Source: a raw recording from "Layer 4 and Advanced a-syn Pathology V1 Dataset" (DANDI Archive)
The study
Alpha-synuclein preformed fibrils, which seed Lewy-like aggregates, were injected into mouse primary visual cortex (V1). Neuronal calcium was then imaged in vivo to follow activity in layer 4 (3-6 months after injection) and at an advanced stage of pathology (11-13 months).

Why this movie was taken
It is one of many recordings in the collection, a spontaneous activity run in live Thy1-jRGECO1a mouse 1225, 11 months after injection. The file does not say whether this mouse received fibrils or was a control. Two-photon imaging of jRGECO1a, a red calcium indicator in excitatory neurons that brightens when they fire; it does not label aggregates. Left: fluorescence, fixed contrast. Right: the same field as dF/F above each pixel's 30th percentile in this clip, 0% (black) to +69% (white); fine speckle is noise and embossed edges are tissue motion. The clip runs 0-59.6 s in 150 frames, about 0.4 s apart, each averaging 4 raw frames (10 per second); it is an excerpt, raw frames 2131-2730 of 3000. Frames were rigidly aligned and smoothed in time and space, so brief events are blurred. Bleaching was not corrected. Scale not recorded; the view may be rotated or mirrored. The excerpt was not chosen for its content and may be uneventful.

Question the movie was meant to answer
What spontaneous calcium activity, if any, occurs in this field of V1, where, and when?

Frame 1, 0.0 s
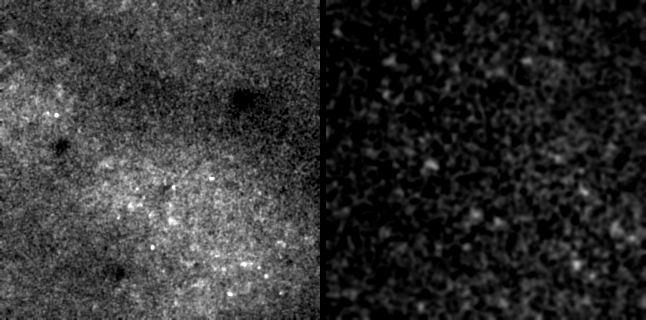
This field is a patch of mouse V1, where excitatory neurons carrying jRGECO1a sit in a dense felt of their own dendrites and axons. When such a neuron spikes, voltage-gated channels admit calcium, the indicator binds it and brightens within tens of milliseconds, and the signal fades as pumps and buffers clear the ion. In V1 of anaesthetised Thy1-jRGECO1a mice it halves within 110-180 ms after a response (PMC6181368), less than one frame here. In awake cortex, firing without a stimulus is usually sparse, punctuated by shared surges tied to arousal or movement. The recording asks whether these neurons still fire spontaneously, and how synchronously, 11 months after injection; treatment is unknown, so no pattern here can be credited to fibrils.

At the start the network looks quiet. Resting fluorescence is mostly diffuse, as expected from neuropil, and few cell bodies stand out. The dark rounded gaps are probably blood vessels, which lack indicator, and the broad dim band may be shadow from a vessel above. The tiny bright puncta could be indicator held in lysosomes or lipofuscin in an aged brain; they are not labelled aggregates. In dF/F, only a few small, scattered patches rise above the speckle, perhaps weak calcium signals in single cells or processes, though one frame cannot separate them from noise. No field-wide surge is under way.

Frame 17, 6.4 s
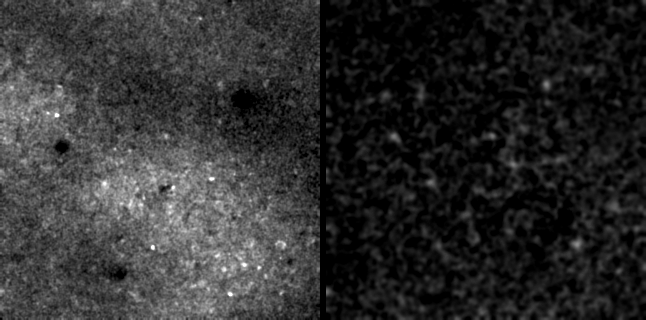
A few small sites fire out of step with one another while the network around them stays quiet. One, at the edge of the brighter neuropil, brightens by 1.2 s, peaks at 2.0 s and is gone by 3.2 s; it then fires again almost as strongly, rising at 5.2 s, peaking at 5.6 s and weakening by 6.4 s. Another, beside a steady bright punctum near the small vessel-like gap, starts around 2.0 s, peaks near 2.8 and again near 4.8 s, and has faded by 6.4 s. A third, weaker site between them and the largest gap lights at 2.0-2.8 s and again near 4.4 s, and a far-side site lights from 2.4 to 4.0 s.

The two-peaked event far outlasts the indicator's decay, so it probably reflects at least two bouts of spiking. Its neighbour's constancy argues against focus drift. These compact sites could be small somata or dendrites cut in cross-section; without a scale I cannot say. The punctum at the slow site need not itself respond to calcium, because it may lie inside or over a cell that fires around it. Most of the scattered patches at 0.0 s did not persist and were probably noise.

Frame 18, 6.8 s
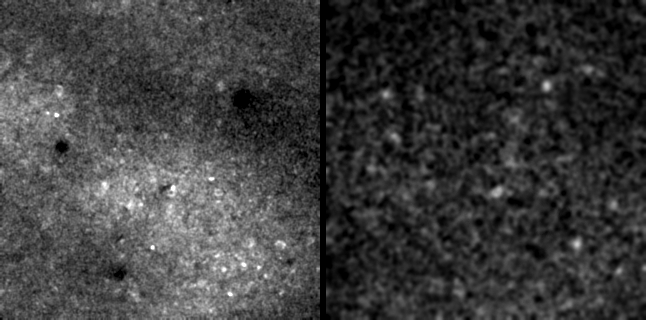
The network leaves its quiet state for a moment: in 0.4 s the neuropil brightens by roughly a tenth across the whole field, while a handful of compact sites rise above it. A shared rise this diffuse fits many dendrites and axons admitting a little calcium together, as neuropil does when arousal or movement recruits cortex. The clearest new local signal sits against the small irregular dark gap in the central neuropil, where a small profile around a steady punctum lights up and so alters the gap's apparent outline. A site beside the largest gap and one at the edge of the brighter neuropil, both present at 6.4 s, stay active, and a small rounded profile that could be a soma shows beside that large gap.

Tissue movement is the alternative, but it gets little support here. The dark interior of the small vessel-like gap does not brighten with the tissue, and the fine texture of the unlit neuropil is as it was before. A brief shift within one averaged frame cannot be excluded, and behaviour was not recorded, so the cause of the lift is open.

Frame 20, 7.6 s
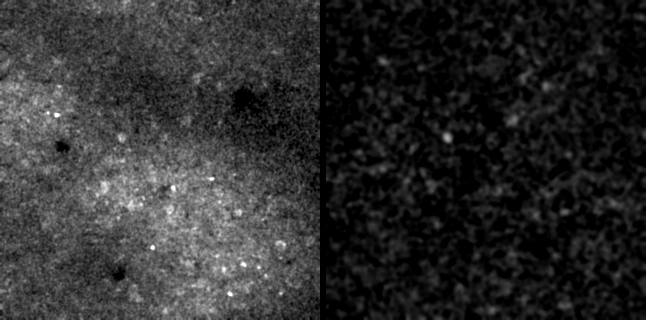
The shared lift proves short-lived: it holds through 7.2 s and has collapsed across nearly the whole field by 7.6 s. This speed does not count against calcium. In other Thy1-jRGECO1a mice the signal halves within 110-180 ms after a response (PMC6181368), so a brief neuropil activation should be gone within a frame or two. The site against the irregular gap fades in the same step and the gap regains its outline, as expected if a small profile there fired and stopped. The unlit neuropil keeps its fine texture through the rise and fall, so a brief shared activation of dendrites and axons is at least as likely as tissue movement, though neither is proven.

One site behaves differently. A small rounded profile at the upper edge of the central neuropil appears by 7.2 s and stays bright as its surroundings drop. It is probably a single soma or process firing on its own, but a structure carried into focus would look similar; a fade without accompanying tissue shift would favour calcium.

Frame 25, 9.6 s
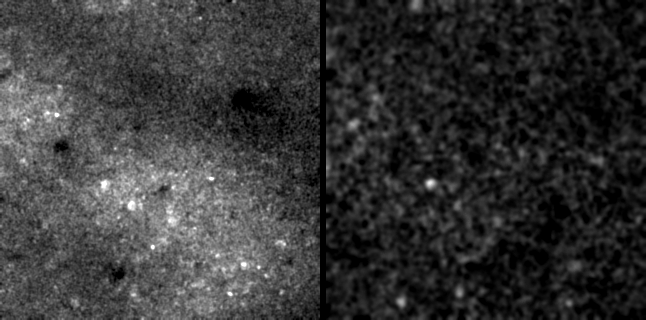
Activity passes between small, separate sites rather than spreading through the network. The rounded profile at the upper edge of the central neuropil dims at 8.0 s and is lost by 8.4 s. Vessel-like gaps barely change shape during the first step, so this stepwise fade modestly favours calcium clearance after local firing, although the whole field also dimmed at 8.0 s.

A loose cluster of sites near the steady puncta on the far side of the neuropil then lights at 8.4-8.8 s and weakens by 9.6 s. Another site, beyond the largest nearby gap, builds from 8.8 to 9.2 s.

The strongest signal, at the neuropil's near edge, rises from almost nothing at 8.8 s to a bright compact profile by 9.2-9.6 s, probably a small soma or process firing. The irregular gap narrows over the same moments, its adjacent punctum dims, and dF/F lifts diffusely at 9.6 s, so a depth shift could contribute.

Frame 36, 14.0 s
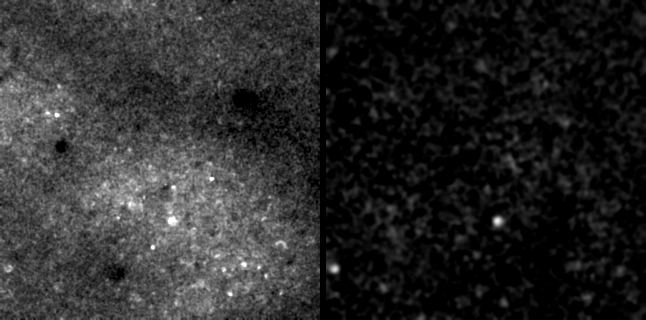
Firing stays sparse and keeps moving between sites, with no network surge. The profile at the neuropil's near edge fades after 9.6 s and is lost by 10.4 s, while two sites deeper in the central neuropil light together, peak at 10.0 s and fade by 11.2 s. One of these, below the irregular gap, rises again from 13.6 s and returns much more strongly at 14.0 s as dF/F across the field falls. Its rise is therefore local and probably reflects a new burst of calcium entry.

Near the small vessel-like gap, a site at one member of the steady pair brightens from 12.0 s, peaks around 13.2 s and is back near baseline by 14.0 s, while its partner changes little. This is probably the slow site seen at 2.0-6.4 s, so its activity recurs, perhaps as repeated spikes. A far-side punctum also lights at 13.2 s and fades.

At the tissue edge, a small ring appears by 13.2 s, peaks at 13.6 s and is already declining at 14.0 s. Its dark centre and bright rim fit cytoplasm around an indicator-poor nucleus, so this is probably a cell body firing briefly.

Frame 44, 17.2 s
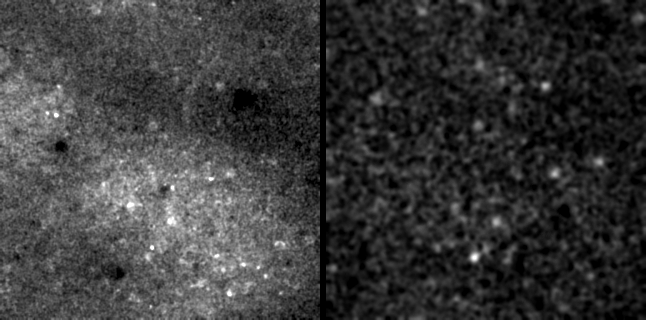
The network moves from isolated firing to a broader, still ambiguous rise. The site below the irregular gap stays bright at 14.4 s, weakens by 15.2 s and is nearly gone by 15.6 s while its surroundings stay quiet, so a short train of spikes that tapers off is the best explanation. The ring at the field edge loses most of its signal between 14.0 and 14.4 s, a fall quick for this movie but no faster than jRGECO1a can release calcium.

By 16.8 s the same central site brightens again, more weakly, and the strongest new signal appears beside a steady punctum below it. A rounded profile, possibly a soma, also brightens beside the largest gap, and at 17.2 s two sites stand out on the neuropil's far side. Diffuse dF/F rises too, and this time the fine texture of the unlit tissue changes slightly with it, unlike the lift at 6.8 s. Some depth movement therefore probably contributes, perhaps alongside arousal-linked activity; the lift has not yet collapsed.

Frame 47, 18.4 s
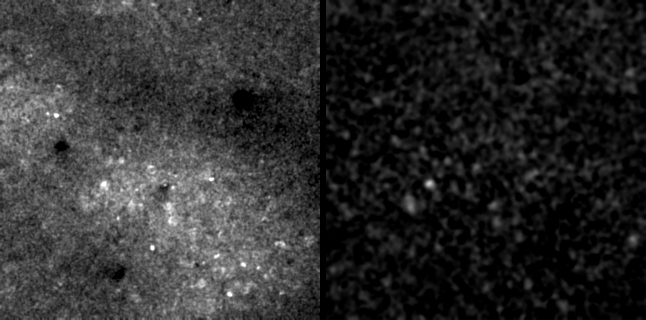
The broad rise ends and activity shifts to the neuropil's near edge. Diffuse dF/F peaks at 17.6 s, then falls over two steps by 18.4 s. That is slower than the indicator itself needs, so any neuropil firing probably tapered off, but tissue movement clouds this lift: the unlit texture is altered most at 17.6-18.0 s, and over that step a bright punctum in the near neuropil and another beside the irregular gap dim together. The first barely stood out in dF/F beforehand, so its loss looks more like leaving focus than ending a burst.

The strong site beside the lower steady punctum is clearer. It weakens by 17.6 s and is gone by 18.0 s while its neighbour stays bright, as expected after local firing. The site below the irregular gap lasts until 18.0 s, joined by one just above, then both fade.

At the near edge, a compact profile and an elongated patch beside it stand out by 18.0 s, and the compact one strengthens at 18.4 s as the field darkens. Neighbouring processes or small somata may be firing together, though the depth shift could have exposed them.

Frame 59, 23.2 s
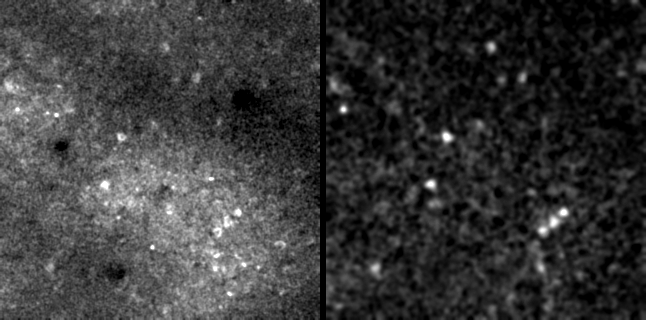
The network falls to its quietest state so far, then more sites become active together than at any earlier moment. By 20.0 s, a site beside the steady pair near the small vessel-like gap and several smaller neighbours light together, then largely fade by 20.8 s. By 21.6 s dF/F is nearly dark across the field.

The compact profile at the neuropil's near edge, already dim by 19.2 s, flares alone from 22.0 s and peaks at 22.4 s against this quiet background. Its isolation makes calcium entry from local firing more likely than a depth shift, strengthening the case that it is an active soma or process.

By 23.2 s about a dozen sites are lit across the field, against one at 22.4 s: a rounded profile at the neuropil's upper edge, scattered sites outside the neuropil and three beads in a row on its far side. Some far-side sites show as small rings in raw fluorescence, so they are probably neighbouring cell bodies rather than swellings on one process. Diffuse dF/F rises too and the unlit texture shifts modestly, so the brain probably moved. But a similar shift at 17.6 s lit fewer sites, so movement alone explains this poorly. Arousal or an animal's movement may have recruited these cells; behaviour was not recorded.

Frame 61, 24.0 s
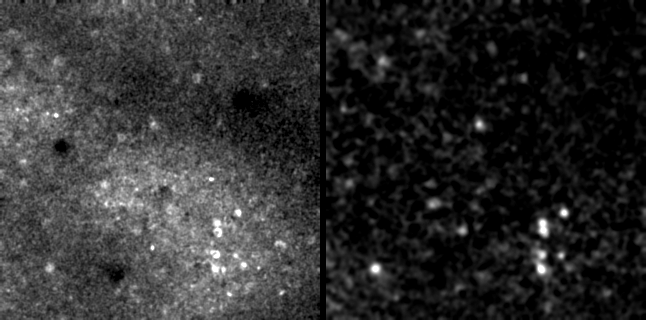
The broad recruitment continues while its members change: activity passes to the neuropil's far side as its near side falls silent. Diffuse dF/F drops in two steps. The upper-edge profile dims to nearly nothing by 24.0 s, and the near-edge profile halves by 23.6 s; both falls are within what jRGECO1a can follow as calcium clears.

On the far side, the outer bead of the row persists but the middle one disappears, and a new site appears just above the inner bead. That weakens the idea of one process firing along its length. Two sites below strengthen together. Several of this group are rings in raw fluorescence, about as wide as the small vessel-like gap and with a dark centre, as cytoplasm around an indicator-poor nucleus would look, so they are probably somata. Neighbours may be firing together, but the tissue is displaced sideways from about 24.0 s and its unlit texture is altered, so a small depth shift may also help reveal or hide members.

A rounded profile outside the neuropil, near a vessel-like gap, brightens steadily as the field darkens. It was not visible before 23 s, and a rise against falling surroundings makes it a better candidate for local firing.

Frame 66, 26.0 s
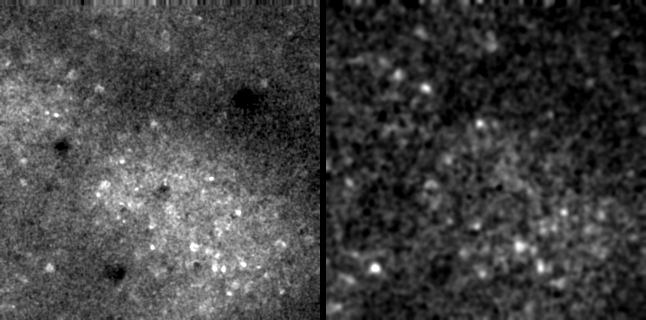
The far-side group fires for longer than one spike would sustain, then quiets member by member. Through 25.2 s the surrounding network stays quiet and the vessel-like gaps keep their shape. During this period the inner pair's lower member fades ahead of its partner, and one of the two sites below dims while the other stays bright. This staggered loss over about a second fits spiking that ends at different times in different cells better than a shared focus change, and strengthens the case for real firing that I left open at 24.0 s. The tissue has been displaced since about 24.0 s, so a steady shift in depth could still have helped bring the group into view.

The profile outside the neuropil and another just above its upper edge stay bright throughout, probably through repeated spiking.

From 25.6 s diffuse dF/F climbs, strongly by 26.0 s, as the remaining far-side sites weaken. A new site lights beside them, and two more appear in the outlying tissue. The sideways displacement is largest from 25.6 s, so the animal or its brain is probably moving, and the neuropil rise may be movement-linked activation, motion or both.

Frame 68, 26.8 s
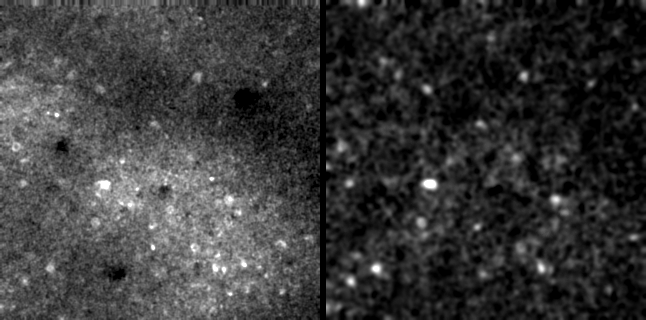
Recruitment widens: about sixteen sites are now active across the field at once, and a compact profile at the neuropil's near edge produces one of the strongest local calcium signals so far. It is weak at 26.0 s, jumps by 26.4 s and stays at least as bright at 26.8 s while diffuse dF/F drops, so its rise is not just part of the field-wide change. It is probably the site that flared at 22.4 s, firing again in a sustained burst, though its broader shape may include a neighbouring process.

Elsewhere, activity changes hands. On the far side, one profile declines stepwise as its spiking wanes, while the site below it stays bright and another above builds to a clear peak at 26.8 s. The profile outside the neuropil remains active, and a smaller neighbour brightens.

The diffuse lift lasts through 26.4 s and then falls. The tissue stays displaced sideways throughout, and a small ring near its edge and a rounded profile beside the largest gap sharpen as the lift falls, so a depth shift probably contributes. Many separate neurons firing during a movement is still the simplest reading, but their common drive is inferred, not seen.

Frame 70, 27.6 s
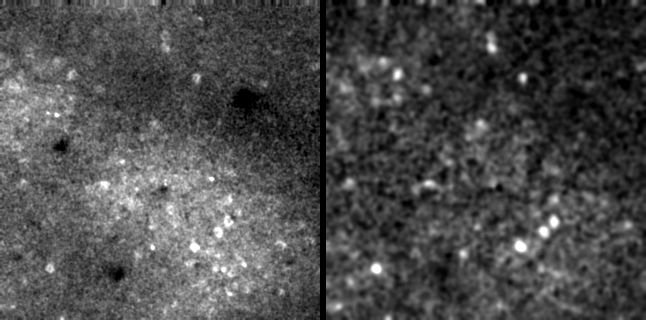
Three far-side sites in a row become active together, the clearest coordinated local signal so far. They are faint or absent at 26.8 s, rise together at 27.2 s while the near-edge profile and vessel-like gaps hold steady, then brighten further by 27.6 s. The innermost was already a faint ring in raw fluorescence and fills in as it brightens, so calcium entry probably explains its rise better than arrival in focus. The other two look like small rings too, which favours neighbouring cell bodies, perhaps sharing input, over swellings on one process. These outer two match the inner and middle beads of the row at 23.2 s, but the innermost is the cell that lit beside the group at 26.0 s, so the row is a new combination.

The near-edge profile stays bright through 27.2 s, then weakens by 27.6 s. The small tissue-edge ring vanishes and the lower far-side pair dims at that moment, while diffuse dF/F rises again. The tissue is still displaced, so a depth shift may exaggerate the row's final brightening. About seventeen sites are lit across the field at 27.6 s, the most so far, and the profile outside the neuropil stays active throughout.

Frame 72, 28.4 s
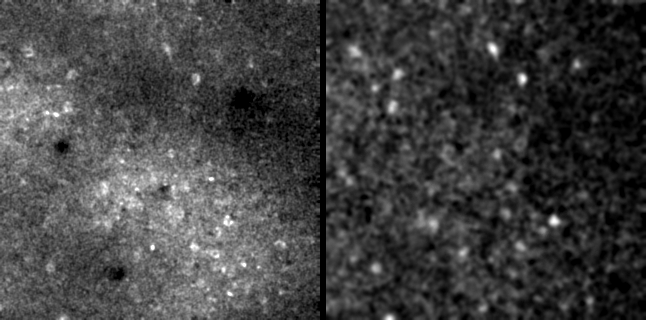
The far-side row holds its coordinated activity briefly, then comes apart. All three sites stay bright at 28.0 s with little change, although the near-edge profile has lost its remaining signal. That supports calcium entry in the row rather than a by-product of the diffuse lift at 27.6 s. By 28.4 s the inner and middle sites lose nearly half of their signal while the outer one grows slightly brighter, so the three are probably separate cells, with firing that overlaps but does not end together. The inner site returns to a faint ring, as expected if calcium is clearing from cytoplasm around an indicator-poor nucleus.

A loss of half within 0.4 s is well within the indicator's own decay, so the drop needs no focus change. Movement is still present, though: the sideways displacement of the tissue ends over the same step, a ring appears beside the inner site and others near the steady pair, and dF/F begins to fall. Two profiles in the outlying tissue remain bright through the change, consistent with sustained firing there. Those newly exposed near the steady pair are less certain.

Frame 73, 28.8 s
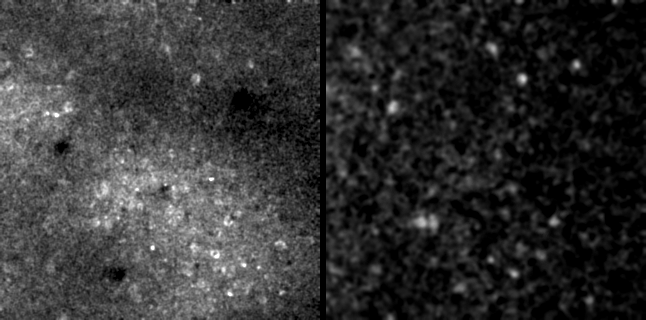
Activity shifts from the far-side row back toward the neuropil's near margin, while the wider network goes quiet. Of two adjacent profiles there, one was already active at 28.4 s and holds its signal, and its fainter neighbour doubles as dF/F falls across the field. The neighbour's rise is therefore local, probably fresh calcium entry. They lie apart from the compact profile that fired at 26.4-27.2 s and from the elongated patch at 18.0 s, so they are other cells or processes, perhaps sharing input or belonging to one neuron.

The row's last bright site, on its outer side, loses more than a third of its signal as its inner neighbours go dark, so its firing outlasted theirs only briefly.

Fine puncta sharpen around the near-margin pair and a far-side ring becomes crisper as the displaced tissue settles, so focus may contribute to both changes. Two outlying profiles and the ring beside the steady pair stay bright through this step; the ring's persistence does not yet show that it is firing.

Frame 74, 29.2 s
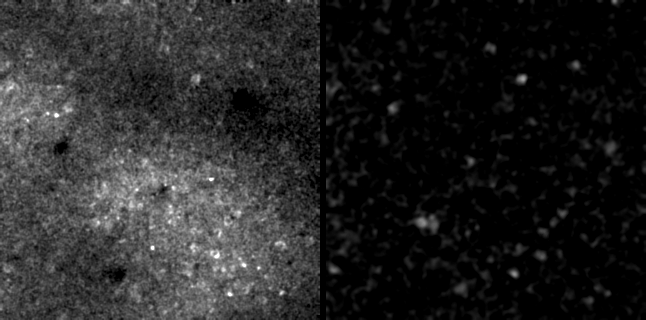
The bout of shared activity ends: the network drops to a diffuse level as low as any so far, and only a few sites keep a clearly elevated calcium signal, against fifteen or more a second earlier. Within 0.4 s dF/F falls to or below baseline across most of the field. This is probably a return to rest. The neuropil has been fading since 28.0 s, each step no faster than calcium clears, the sideways displacement of the tissue is over, and the unlit texture again matches the rest of the recording. Settling of the tissue may add to the loss, since the irregular gap changes shape and the far-side ring that had just sharpened dims.

The near-margin pair and the ring beside the steady puncta dim along with the background but still stand out from it, so their firing may not have ended. The brightest outlying profile holds up best, while the two flanking it weaken.

Two faint sites rise as the field falls, one at the neuropil's upper edge and one in the outlying tissue beyond the large vessel-like gap. These could be fresh local firing or profiles newly brought into focus; their persistence should help decide.

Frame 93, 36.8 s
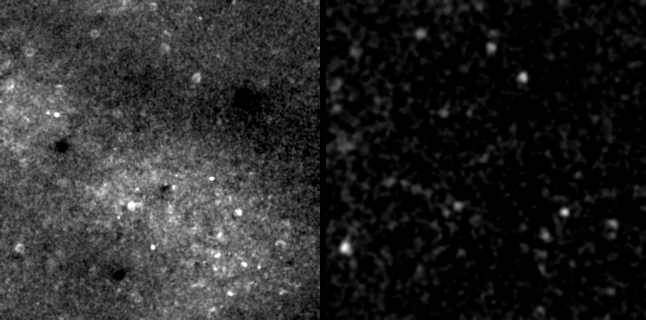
The network wakes again from its quietest state: two or so sites are lit at 30.4 s and about a dozen by 31.6 s, a level that lasts until about 36 s. Far-side cells lead. At 30.4 s only one of them is bright, against near-dark dF/F. By 31.6 s it has been joined by two neighbours further out, making the same row as at 23.2 s rather than the row at 27.6 s, and by the pair below. The inner cell leads early, the outer one rivals it by 32.8 s, the middle one peaks at 33.6 s, the inner one dominates again at 34.4 s, and by 36.8 s the outer cell alone stays strong. This shifting leadership suggests separate neurons with partly shared input. The unlit tissue looks much as it did before the movement, so focus explains little of it.

Two ring-like profiles just above the neuropil light together from 31.6 to about 33.6 s, then fade. A ring near the tissue edge stays bright from 32.8 s and peaks near 35.6 s, even as diffuse dF/F rises and falls, so it is probably spiking repeatedly. Two outlying profiles also stay active; a third is active again only at 31.2-32.4 s.

Two sites flanking the irregular gap light at 35.2-36.0 s and are gone by 36.8 s, probably a brief local event. The faint new sites at 29.2 s did not persist.

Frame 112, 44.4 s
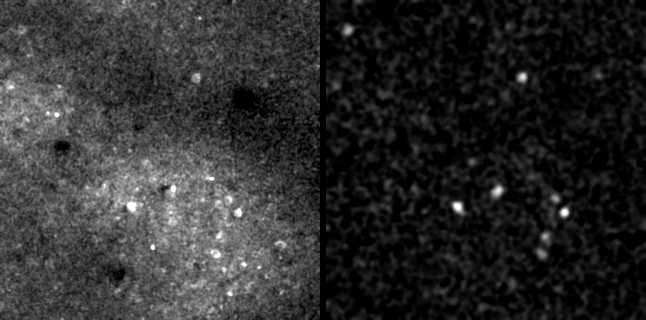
Two profiles in the central and near neuropil fire repeatedly, while a long bout at the tissue edge ends. By 38.0 s a near-neuropil profile and the site beside the irregular gap are bright. This near-neuropil profile is not the one that burst at 22.4 and 26.4 s, which stays silent; it is the site that fired briefly at 10.0 s. Both active sites weaken toward 40.8 s and recover by 42.0 s. The gap site is strong from 38.0 to 39.2 s as its partner dims, peaks again at 41.6 s, then sags around 42.8-44.0 s while the partner peaks, and both are strong at 44.4 s. They are probably separate neurons or processes with partly shared drive. Their persistence against a quiet background favours repeated calcium entry.

The tissue-edge ring dips at 38.8 s, recovers by 39.6 s, then declines and is nearly gone by 42.8 s. The dark gap beside it remains and the unlit tissue around it is unchanged, so its spiking probably waned; a quiet jRGECO1a cell is simply dim and loses its outline.

The far-side cell that was strongest at 36.8 s dips at 38.0 s, then stays bright from 39.2 s. One outlying profile remains active throughout; its neighbours fade by about 42 s.

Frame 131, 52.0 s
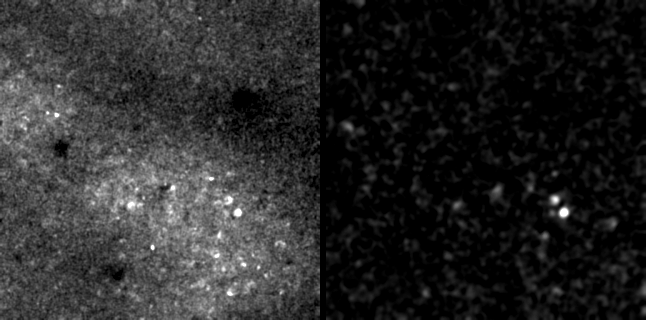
The far side of the neuropil takes over as the central sites fall silent. The near-neuropil profile and the site beside the irregular gap lose most of their signal by about 46.0 s; the first returns weakly at 47 s and both show only a trace at 52.0 s. Two sites just beyond the near-neuropil profile light at 48.0-49.2 s with outlying sites on the same side, while diffuse fluorescence rises by some 8% on that side and hardly at all on the far side. The unlit texture does not change, so this looks like a brief regional activation rather than movement.

On the far side, the cell that was bright at 44.4 s dims at 45.6 s while one below it flares, peaking at 45.2 s. It then builds a sustained bout with its adjacent neighbour: the neighbour leads at 48.0 s, the original cell by 49.2 s, and both are strong from 50.8 to 52.0 s. Because they strengthen against a dark field and change rank, these are probably two neurons firing repeatedly with partly shared input.

The long-active outlying profile weakens by 46.8 s and is lost by 49.6 s. Its dim ring can still be made out in raw fluorescence and the tissue around it is unchanged, so it stays in focus and its spiking has probably stopped.

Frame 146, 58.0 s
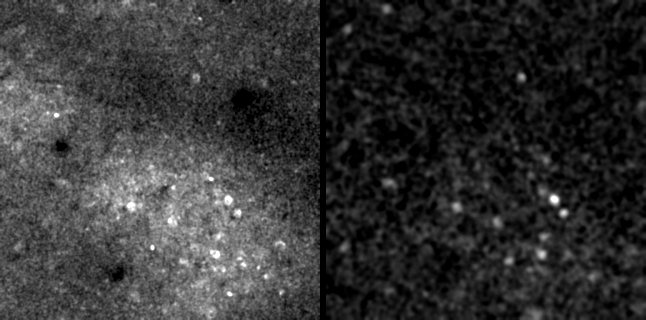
Activity leaves the far-side pair, passes briefly through several scattered sites, then returns to the pair. The member that dominated at 52.0 s is still bright at 52.8 s but is overtaken by its neighbour at 53.6 s, and the neighbour peaks at 54.4 s while the first is weak. Both are nearly silent at 56.0 s, and when the bout resumes at 57.2-58.0 s the neighbour leads again. This change of leadership strengthens the case for two separate neurons with partly shared drive.

Meanwhile the site beside the irregular gap flares at 52.4-52.8 s and is gone by 54.0 s, just as the near-neuropil profile becomes bright and a cell below the pair lights at 53.6-54.0 s. The near-neuropil profile stays strong at 55.2 s, then declines gradually, as expected when spiking wanes and calcium clears.

At 55.2 s the outlying profile near the largest gap, firing again since 54.4 s, and two far-side sites are bright together. The far-side sites are largely gone by 56.0 s, while the outlying profile only dims and persists. Loosely shared input is possible, but these differing decays argue against a sustained network event. The mild diffuse lift at 58.0 s comes with no clear change in the unlit tissue, so its cause is open.

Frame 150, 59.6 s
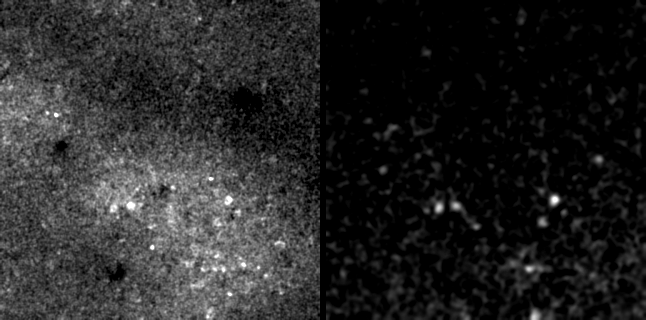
Activity recruits the neuropil's near side again as the far-side bout continues. One near-neuropil profile is weakly active at 58.0 s; a second, which last fired at 48.0-49.2 s, lights right beside it at 58.4 s and is the stronger by 58.8 s. It peaks at 59.2 s and dims slightly by 59.6 s, as diffuse dF/F falls, so local calcium entry probably explains its signal. A third spot strengthens nearby, and by 59.6 s a thin strand seems to join it to the first profile. These two may be parts of one dendrite or axon, though motion can also draw such edges.

On the far side, the leading cell stays bright while its partner fades, and another neighbour lights from 58.8 s. Rings below them fade by 58.8 s as nearby puncta stand out, which could be calcium clearing or a small depth shift. The diffuse lift at 58.4-58.8 s resembles that at 6.8 s in leaving the unlit texture unchanged, and it is gone by 59.6 s.

Overall, the clip shows sparse local firing up to about 22 s, a broad recruitment of separate cells at 23-28.4 s during tissue movement, and a more active state afterwards in which neighbours fire in overlapping bouts.

